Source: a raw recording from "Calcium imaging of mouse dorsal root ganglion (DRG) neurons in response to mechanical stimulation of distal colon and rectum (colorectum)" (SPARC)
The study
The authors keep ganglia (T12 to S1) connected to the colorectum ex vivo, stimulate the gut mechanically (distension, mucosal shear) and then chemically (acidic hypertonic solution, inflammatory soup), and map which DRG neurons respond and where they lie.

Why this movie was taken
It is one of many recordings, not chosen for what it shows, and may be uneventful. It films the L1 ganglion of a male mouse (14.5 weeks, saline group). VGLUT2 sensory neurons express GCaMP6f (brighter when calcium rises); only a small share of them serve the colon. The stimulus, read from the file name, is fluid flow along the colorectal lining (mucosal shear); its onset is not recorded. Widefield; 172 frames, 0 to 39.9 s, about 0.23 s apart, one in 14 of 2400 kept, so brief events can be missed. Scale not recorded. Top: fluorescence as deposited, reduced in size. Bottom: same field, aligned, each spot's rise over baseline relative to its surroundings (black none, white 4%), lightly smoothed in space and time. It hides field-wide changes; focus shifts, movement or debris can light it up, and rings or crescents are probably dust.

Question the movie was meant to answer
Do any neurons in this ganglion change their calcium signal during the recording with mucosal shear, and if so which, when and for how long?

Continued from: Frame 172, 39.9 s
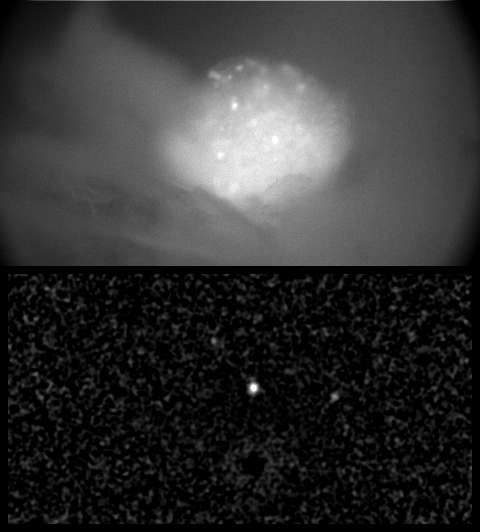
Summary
The L1 ganglion holds sensory cell bodies whose peripheral branches can carry spikes from the colorectum. Spikes invading a soma open calcium channels, and GCaMP6f brightens until calcium is cleared.

Most neurons stayed at baseline while a few fired intermittently. A neuron near the margin facing the nerve-like tissue may have fired weakly at about 2 s and probably gave a brief burst at 5.6 to 8 s. A neighbour, the "second neuron", gave bursts about two seconds apart from 7.7 to about 13 s, with a last weak one at 14.5 s. A stronger responder across the ganglion rose at 8.2 s and faded by 12.6 s. After a quiet spell, the marginal neuron, at the same site, filled from 22.6 s, held a plateau from about 26 to 28 s, declined slowly to about 31.5 s, and cleared its calcium by about 33 s. Another deep neuron rose steeply from 39.0 to 39.9 s.

The drifting area with no rise is an object dimming the light, probably debris, and neurons beneath it could not be judged.

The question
Partly answered. Four neurons changed their calcium. The clearest is the marginal neuron, active for about ten seconds (22.6 to 32.7 s) and ending in a smooth decay. The strongest early responder lasted about four seconds (8.2 to 12.6 s), and the second neuron about five or six, or seven with its last weak burst. The deep neuron from 39.0 s is convincing, but its duration is cut off. Two weak deep spots (19.6 and 34 s), one beside the second neuron (29 s), a recurring far-margin spot and the edge cluster stay tentative.

Nothing shows that shear caused any response, or that these neurons serve the colon. In another recording of the same field, probably during distension, all four sites also signalled at their own separate times, so their activity is not specific to shear. Mouse mucosal afferents are generally silent at rest, insensitive to distension and rare in the splanchnic pathway, and afferents sensitive to both stretch and mucosal distortion are reported only in the pelvic nerves [PMC6288476]. Ongoing firing unrelated to shear is therefore a serious alternative, though muscular afferents excited by pressure or contraction are not excluded.

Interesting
1. Neurons showed different discharge patterns: one rise lasting about ten seconds against shorter bursts. This could mean slowly and rapidly adapting afferents, or different spontaneous activity. The difference in duration is fairly sure, its cause is not. Repeated timed shear steps with unstimulated control periods, with single-fibre recording or full-rate imaging, would test it; GCaMP6f in this kind of preparation resolved single spikes up to 4 Hz but not reliably at 8 Hz [PMC6513768].

2. The second neuron and the long-firing neuron lie close together on the nerve-facing side but fired at different times. Colonic afferents might cluster there, though two cells are weak evidence, and their separate timing argues against strong coupling. In L6 most colorectal classes were spread through the ganglion, and only high-threshold muscular afferents clustered [PMC6513768]. Retrograde tracing from the colorectum, with maps across several ganglia, would test clustering in L1.

3. Several cell bodies stayed bright throughout without matching transients. They could hold high calcium through damage, or simply express more GCaMP6f. The brightest one reaches the ceiling of the recorded grey levels here, so small rises in it would be hidden. In the other recording of this field, a cell that began bright dimmed over many seconds, so brightness can also be activity. A cell-death dye, potassium depolarisation, and a ratiometric calcium indicator or GCaMP antibody staining would separate these.

